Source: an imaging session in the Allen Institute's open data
# Synapses in layer 1 of one mouse's visual cortex kept their separate messages while the summed glutamate signal faded

The first drifting grating this mouse saw in the session set it moving and raised the glutamate signal on a set of superficial dendrites by 14%. A minute and a half later, the same kind of stimulus raised it by about 1–2%. In between, the mouse had stopped walking, and a 40 µm stretch of the imaged tissue had begun to glow red, probably because the laser was injuring it.

Through all this, single synapses stayed particular. Some released glutamate once for every passing stripe, and some released less when stripes appeared. Four all but ignored moving stripes but answered stationary ones. Two gave a large burst just after stationary stripes had vanished. Another set burst when the mouse began to move in front of an empty screen. These six and a half minutes show how varied the input to layer 1 is, and how quickly its measured total can change.

## The system and the experiment

Layer 1, the outermost sheet of cortex, contains few cell bodies. It consists largely of the top branches of deeper neurons and the axons that contact them. In primary visual cortex those axons come from the main visual relay of the thalamus, from higher-order thalamus, from other cortical areas and from neuromodulatory centres (Frontiers in Neural Circuits, 2022; PMC8918919). A dendrite here can hear about both the image and the state of the animal.

The dendrites in this six-month-old male mouse carried iGluSnFR4f, a surface protein that brightens in green when it binds glutamate and is sensitive enough to report single synapses (Nature Methods, 2025; PMC12904790). The signal therefore describes what arriving axons release. It does not show whether the receiving neuron fires.

A fast two-photon microscope sampled two long strips and six short pieces of dendrite, 35 µm deep, more than 100 times a second. They held 69 distinct active sites, each probably one synapse or a few. The type and number of the parent neurons are unknown, and neighbouring sites need not share a branch. The session was a test of indicators, and a second beam was aimed at two cell bodies 107 µm deep to read a red voltage sensor. Those voltage recordings were not available.

The mouse was head-fixed on a disc and had no task. After 30 s of grey screen came 112 trials, each lasting 2 s and followed by 1 s of grey. In 98 of them stripes drifted in one of 14 directions, at two cycles a second. Seven showed stationary stripes, always at the same angle and position, and seven were blank. Responses below are changes in brightness from the preceding grey, as a percentage of the ongoing level. Times count from the start of imaging.

## 1. The visual response shrank fivefold as the mouse settled

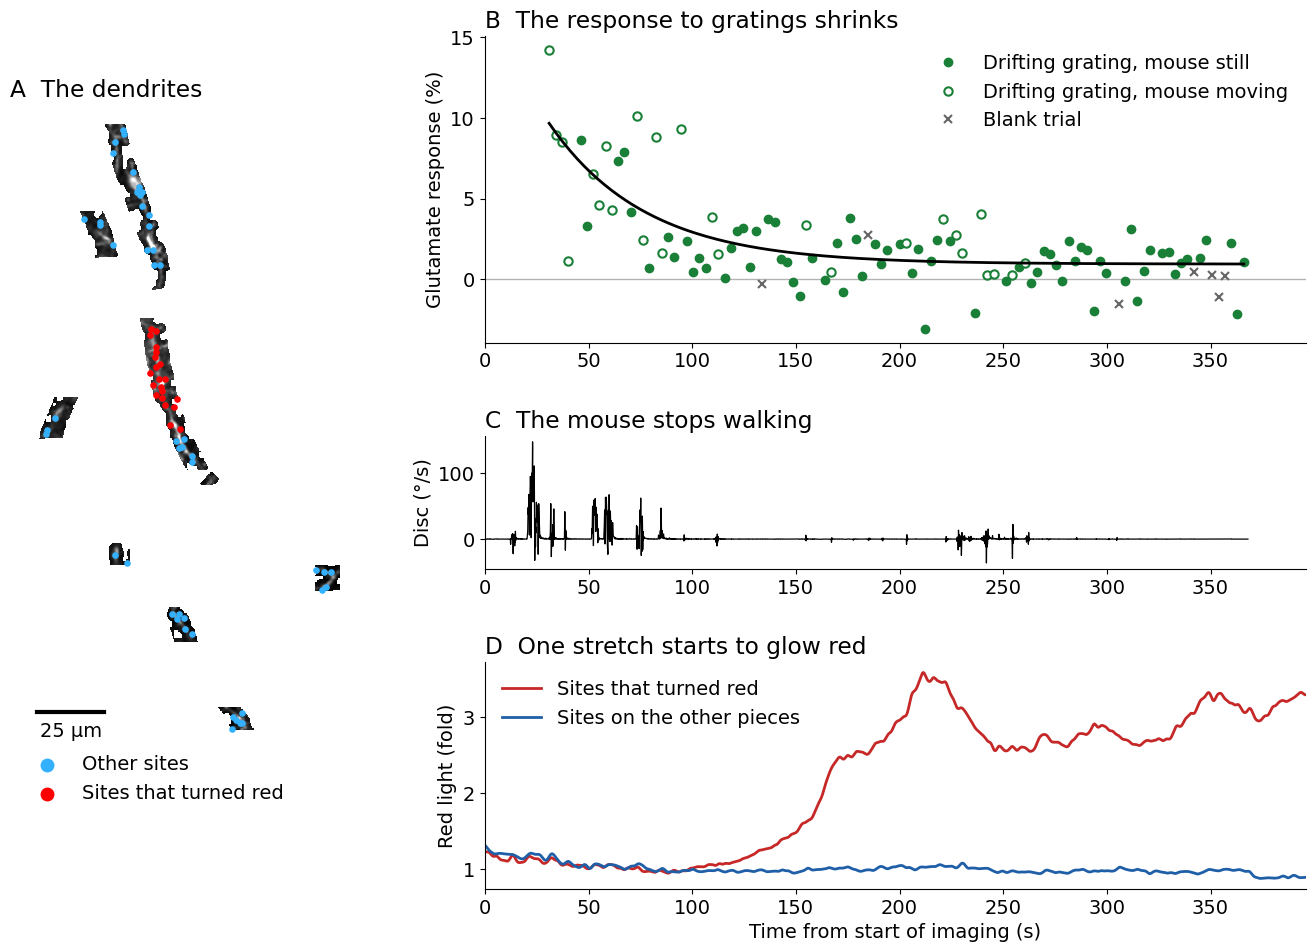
Over the whole imaged field, drifting gratings raised glutamate by 6.0% during their first minute (19 trials) and by 1.2% after 110 s (72 trials). The decline had a time constant of about 43 s (panel B). It reached every one of the 32 sites that gratings excited, leaving aside one exceptional spot described below. Their average response fell about threefold, from 14% to 4%.

Behaviour changed over the same period (panel C). The mouse moved for a third of the first 90 s and turned the disc forward by 581°. Over the remaining four and a half minutes of stimuli it only fidgeted, for a net 5°. Yet movement itself does not account for the large early responses. With the disc still, gratings gave 4.9% early (7 trials) and 1.1% late (60 trials; p < 0.001).

The response fell much further than the brightness. By 110 s the field had dimmed by 16% and the excited sites by 24%. The focus had shifted by about half a micrometre, growing to about 2 µm by the end. Bleaching could still contribute, if it removed working sensor and left an unresponsive background.

The inputs kept their identity, with sites ranking in much the same order early and late (rank correlation 0.70). Late in the session, they still identified which of the 14 directions was showing on 53% of held-out trials, where guessing gives 7%. Much of that information lay in when each site released as the stripes passed, since each grating always started from the same position. Response sizes alone gave 17–35%.

The axons were thus still reporting the stimulus, at lower apparent strength. Behavioural state is known to alter visual responses as early as the thalamus (eLife, 2022; PMC9020820), and an alert state can outlast walking. Falling arousal together with adaptation to repeated gratings is a plausible cause. No pupil record was available to test this, and the laser is a serious rival.

## 2. One stretch of tissue was probably injured during the recording

At about 100 s, red light began to climb along one strip of dendrite (panels A and D above). It had doubled by 163 s, peaked at 3.6 times its earlier level at 212 s, and never returned. Twenty-one sites along roughly 40 µm at least doubled their red light, with a median rise of 2.9-fold. Sites on the other pieces stayed level, at 0.96-fold.

A diffuse glow that builds over minutes is unlike a voltage signal. Rising tissue fluorescence is a known mark of laser damage in mouse brain (PLoS One, 2014; PMC4208781). The experimenter afterwards noted photodamage, with two extremely bright spots, at the location where the two deep cell bodies had been scanned. The red patch is probably part of the same injury, although it lies about 70 µm nearer the surface and could not be matched to the spots.

Most of the fade came before the glow: the decline was about three-quarters complete by 100 s. But it ended deepest on the strip that glowed. Ten excited sites inside the patch kept 15% of their early response, while 17 on other pieces kept 34% (95% interval for the difference, 3 to 42 points). This gap was not yet clear at 90–120 s. Five sites further along the same strip, where the glow was weaker, also kept only 16%. Local injury would explain the difference, but so would one dendrite whose inputs depended more on arousal.

Transmission inside the patch did not stop. After the glow had built up, one site there still answered three of the last four stationary gratings with rises of 76–92%. A plausible account is a widespread fall in drive with local damage added to it. This session cannot say how much each contributed.

## 3. Stationary stripes recruited their own inputs

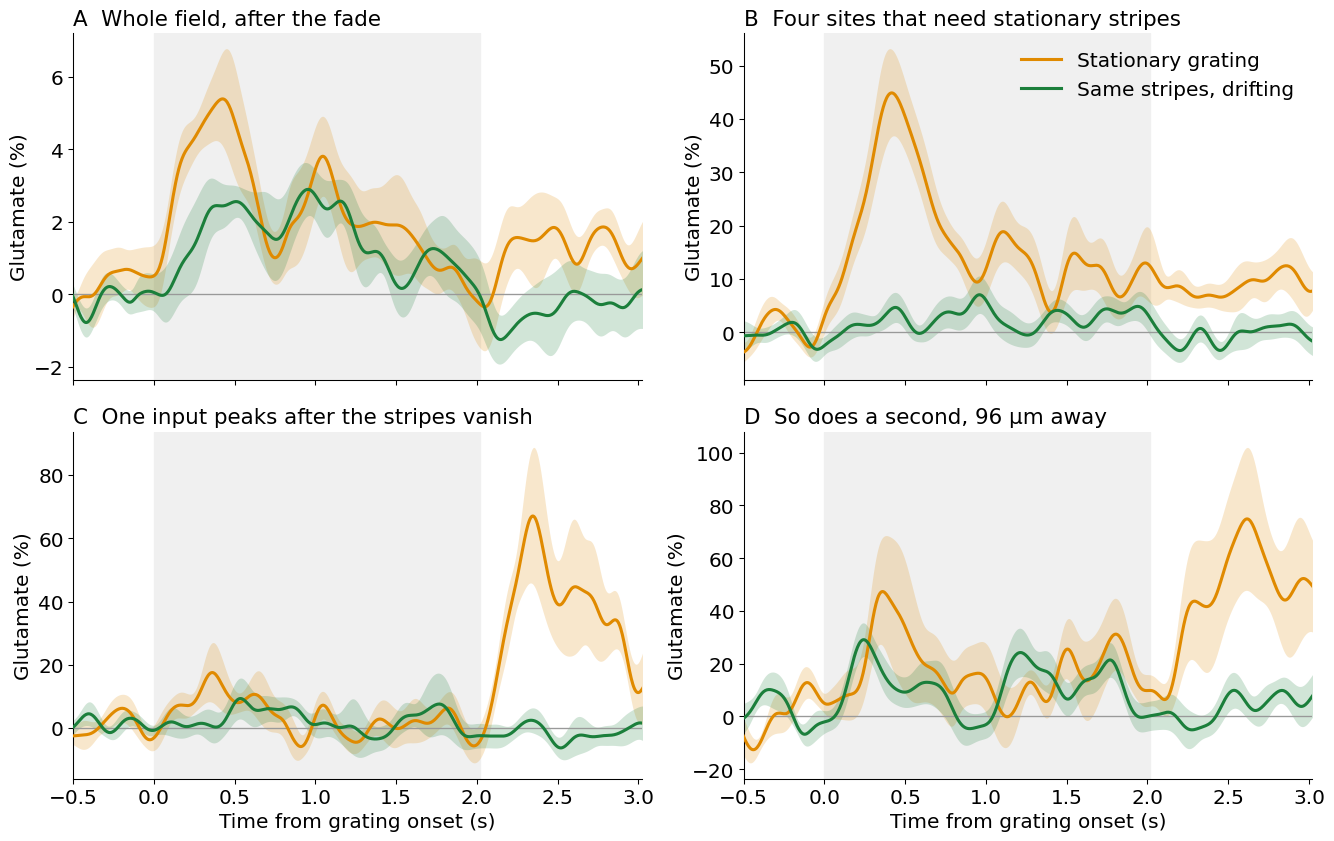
Four sites with little or no response to drifting gratings responded strongly to the stationary one (panel B; bands show standard errors). In the first 0.7 s they rose by 24–44%, compared with 1–4% when stripes of the same orientation drifted. The effect survived a test on unseen trials. Sites picked using six of the stationary presentations exceeded their drifting response on the seventh every time, by 25 points on average.

Each site alone was less dependable. The strongest burst promptly on four of the seven presentations, and another owed half its average to a single burst. Two of the four lay inside the red patch.

The field as a whole leaned the same way. After the fade, stationary stripes raised glutamate by 4.3% in this early window, against 1.6% for drifting stripes (p = 0.003). Against only the nine late drifting trials of matching orientation, the gap was similar but uncertain (4.3% versus 1.9%, p = 0.07; panel A). The advantage was brief, shrinking to 2.3% versus 1.2% over the full two seconds (p = 0.09).

The simplest explanation is that these axons come from neurons preferring still or very slowly changing patterns. Such neurons would also escape the adaptation caused by a long run of drifting gratings. Alternatively, they might signal surprise, since stationary stripes made up only one trial in sixteen. Visual cortex does have circuits that amplify unexpected stimuli (Nature, 2024; PMC11390482).

Rarity and stillness went together here, so the two readings cannot be separated. The equally rare blank trials evoked nothing (0.2 ± 0.5% across the field, and no responsive site). That counts against a general surprise signal, but only weakly, because a blank merely prolonged the grey already on the screen.

## 4. Two inputs burst after stationary stripes disappeared

Two other sites, 96 µm apart, released most strongly when the stationary grating gave way to grey (panels C and D above). In the following second they rose by 41% and 52%. After the same stripes had been drifting, they changed by −2% and 3%. One site rose after all seven stationary presentations and the other after six.

These bursts were slow, peaking about 0.3 s and 0.6 s after the stripes vanished. The mouse was still or nearly so on every occasion, and the remaining sites showed no reliable effect as a group.

One guess is that these axons carry an afterimage. A fixed pattern adapts each patch of retina to either light or dark, so that a uniform screen then acts like the reversed pattern. Drifting stripes adapt all patches equally and leave no such imprint. That would explain why only the stationary grating had this effect.

One detail fits poorly. An afterimage should best drive neurons tuned to the orientation of the original stripes. These two inputs responded best to drifting gratings tilted 45° and about 68° away from it. A rebound from inhibition by a non-preferred pattern is therefore also possible, although neither site clearly dipped while the stripes were on.

## 5. The start of movement brought a surge without any visual stimulus

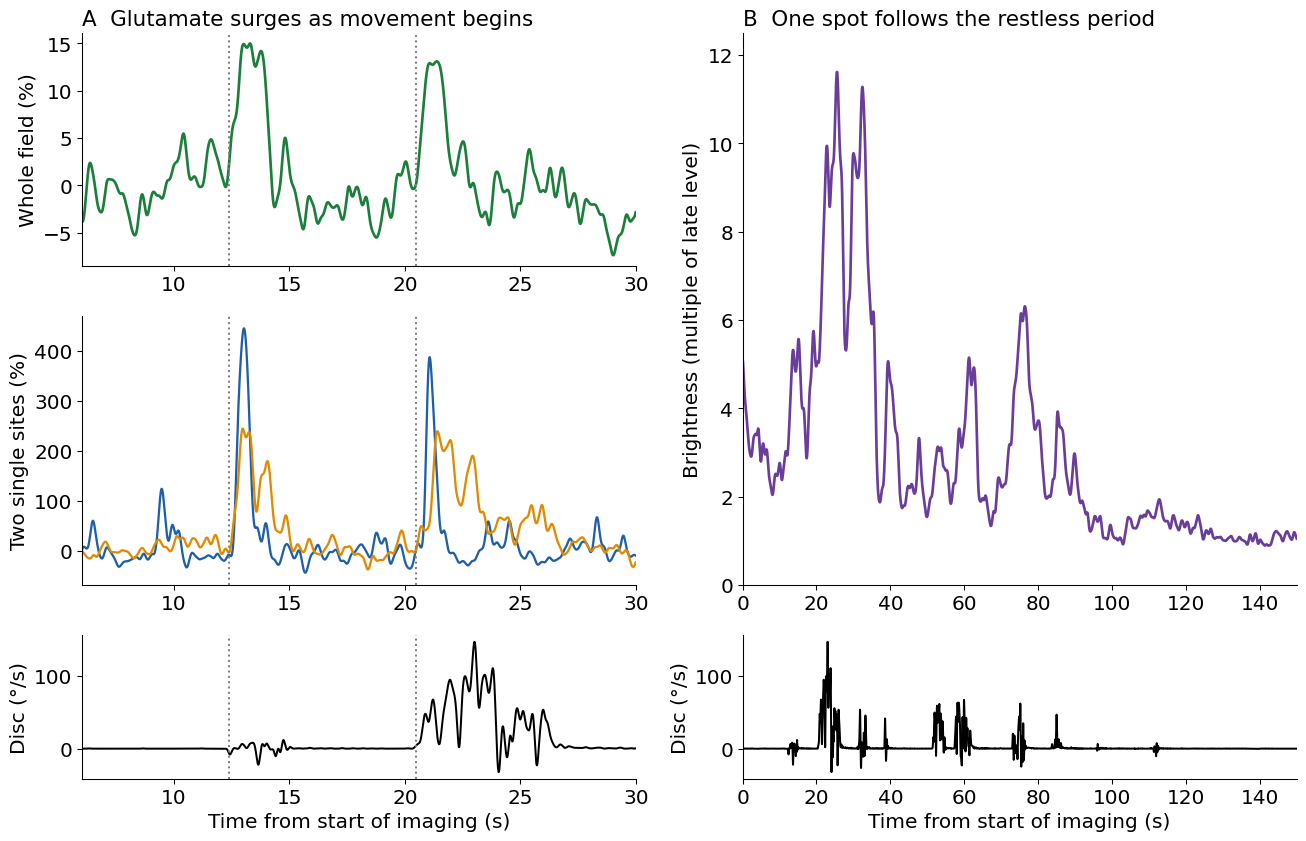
The mouse moved twice during the opening grey screen, once in a small shuffle and once in a six-second walk. Glutamate across the field rose by 12% and 11% over the first 1.5 s, about twice the average early response to a grating (panel A). The shuffle, which barely advanced the disc, was as effective as the walk. Over the next four seconds of the walk the rise fell to 1–2%, even though the mouse went faster. This input marked the start of movement much better than its speed.

Fourteen sites rose by more than 20% on both occasions. In pairs of still periods, at most four did. The strongest sites briefly tripled to quintupled in brightness. How strongly a site responded to one movement predicted its response to the other (rank correlation 0.49) and said nothing about its average response to gratings (0.03).

Motion of the brain is an unlikely cause. Red light rose by only about 3%, and the focus was displaced more in the later part of the walk, when the surge was over.

The surge also sheds light on the visually silent inputs. Twenty-four of the 69 sites (35%) showed no reliable response to anything on the screen. They were somewhat dimmer than the rest, so some may be weak or spurious. But about five were among the 14 that burst with movement, which suggests working synapses carrying other information.

Axons from motor-related cortex or higher-order thalamus could supply such a signal. So could visual axons excited by an eye movement at the start of each bout. The evidence rests on two events, and it did not repeat late in the session: three comparable shuffles near the four-minute mark changed the field by only −1% to 3%. Whatever weakened the visual response may have weakened this one too, although those shuffles came amid gratings.

## 6. One spot followed the whole restless period

One spot behaved unlike any other (panel B above). It swelled and subsided over seconds, rising by at least half in seven of the eight early bouts of movement. At its peak it was four times as bright as in the opening stillness, and nearly twelve times its late level. Its correlation with movement was 0.50, compared with at most 0.32 when the two records were shifted out of register. The link was loose, since one of its largest swells came at about 30 s with the disc still.

The mouse's last forward steps ended at about 86 s. After 91 s the spot never again rose above about twice its late level.

While bright, it flickered more than photon noise would explain, as overlapping release events should. It may face the terminal of a steadily firing axon whose rate follows arousal. If so, it offers a direct view of the change of state proposed for the fade. However, tissue position could account for about half of its early variation, and position itself changes with walking. A bright structure moving in and out of focus remains possible.

## 7. Neighbouring synapses carried different visual messages

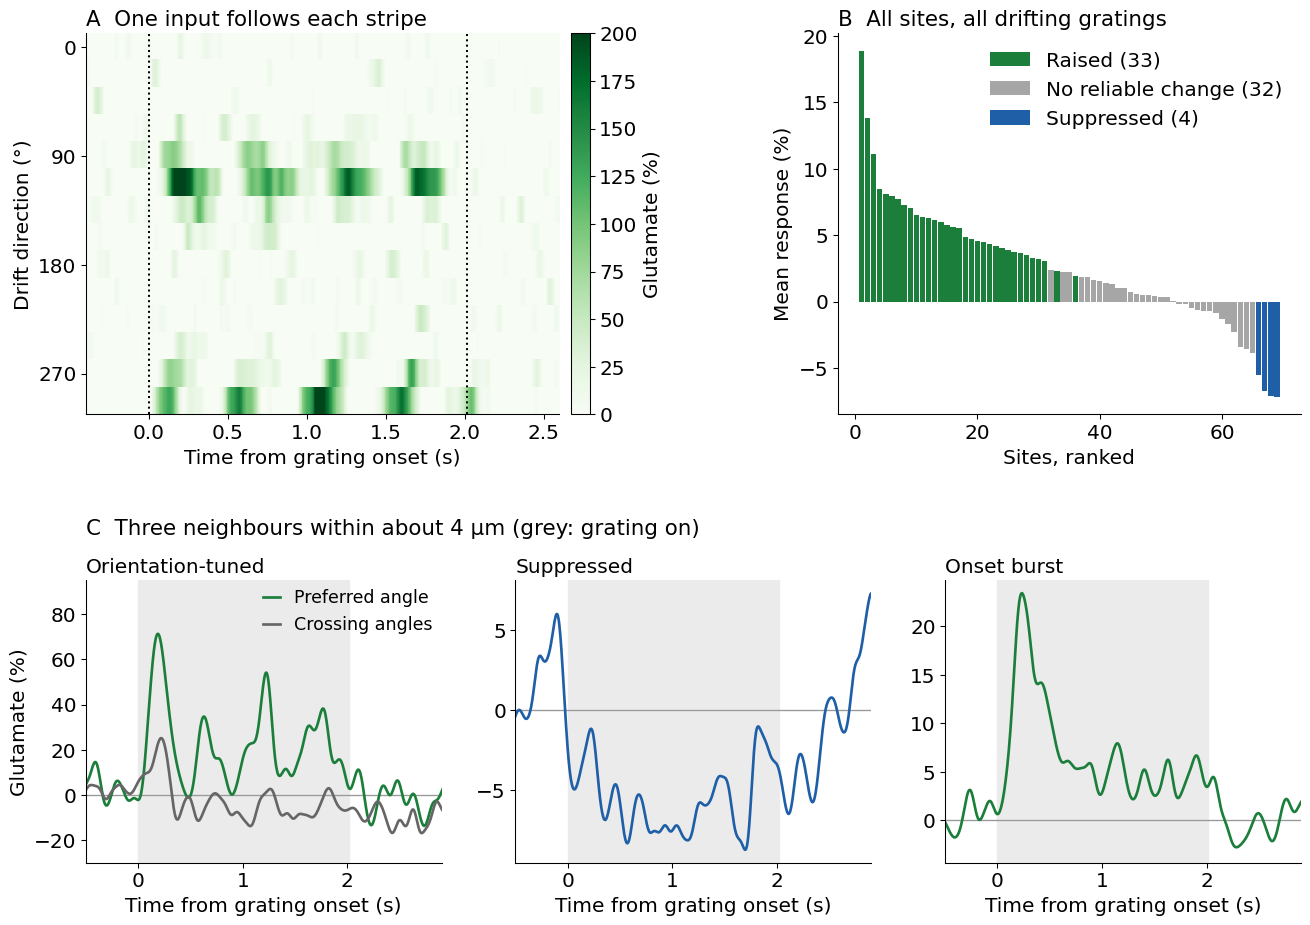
The ordinary visual response reached half its size about 115 ms after a grating appeared. Drifting gratings excited 33 of the 69 sites (48%), by a median of 5.6%, and suppressed four (panel B). Response sizes agreed well between alternate trials (correlation 0.84), and no site responded in red.

At least nine sites were tuned to orientation. On held-out trials they gave a median of 15% near their preferred angle and 1% near the crossing angle. With only seven repeats of each direction, weaker tuning would have been missed. The strongest input rose by 77% along its preferred axis (54% after the fade), in either direction, and not at all across it. It released in four bursts, one for each stripe (panel A).

In all, about 16 sites (23%) followed the stripes' two-per-second rhythm. This is the behaviour of thalamic relay cells and cortical simple cells, which respond according to where light and dark fall. The sites peaked at different moments, so averaging them cut the ripple from about 12% to 4%, close to the 3% expected from unrelated timing. A neuron summing such inputs would receive a much steadier drive than any one of them supplies.

The four suppressed sites fell by 6–7%, and did so in both halves of the trials. A synapse can show such a fall only if it is releasing during grey, so its parent neuron probably fires in the absence of pattern and is inhibited by contrast. Two of the four stayed high through blank trials, as that account predicts. The other two did not clearly do so, and may instead rebound after each grating.

These types lay side by side. Within about 4 µm on one piece of dendrite were an orientation-tuned input, a suppressed input and an input that burst at grating onset (panel C). Across the field, sites 2–5 µm apart were no more alike in direction preference than sites over 30 µm apart (correlations of −0.03 and 0.00). Weak clustering could have been missed, since a site compared with itself on other trials reached only 0.17. But both long strips held a mixture of preferences. Tuned sites on one ranged from 77° to 153°. On the other, a site preferring about 160° lay just over 2 µm from one preferring about 70°, at right angles to it.

## What this session supports

In this one mouse, layer 1 dendrites received closely interleaved inputs about orientation, stripe position, stationary pattern, the removal of pattern and the start of movement. The selective visual responses were still present late in the session, after the summed response had fallen fivefold. That makes them the firmer result, although the stationary-grating effects rest on seven trials.

The origins of the axons are guesses, and so is the role of arousal in the fade. Because the sensor may have been bleaching and the tissue was probably being injured, the size and speed of the fade should not be taken as normal properties of visual cortex.

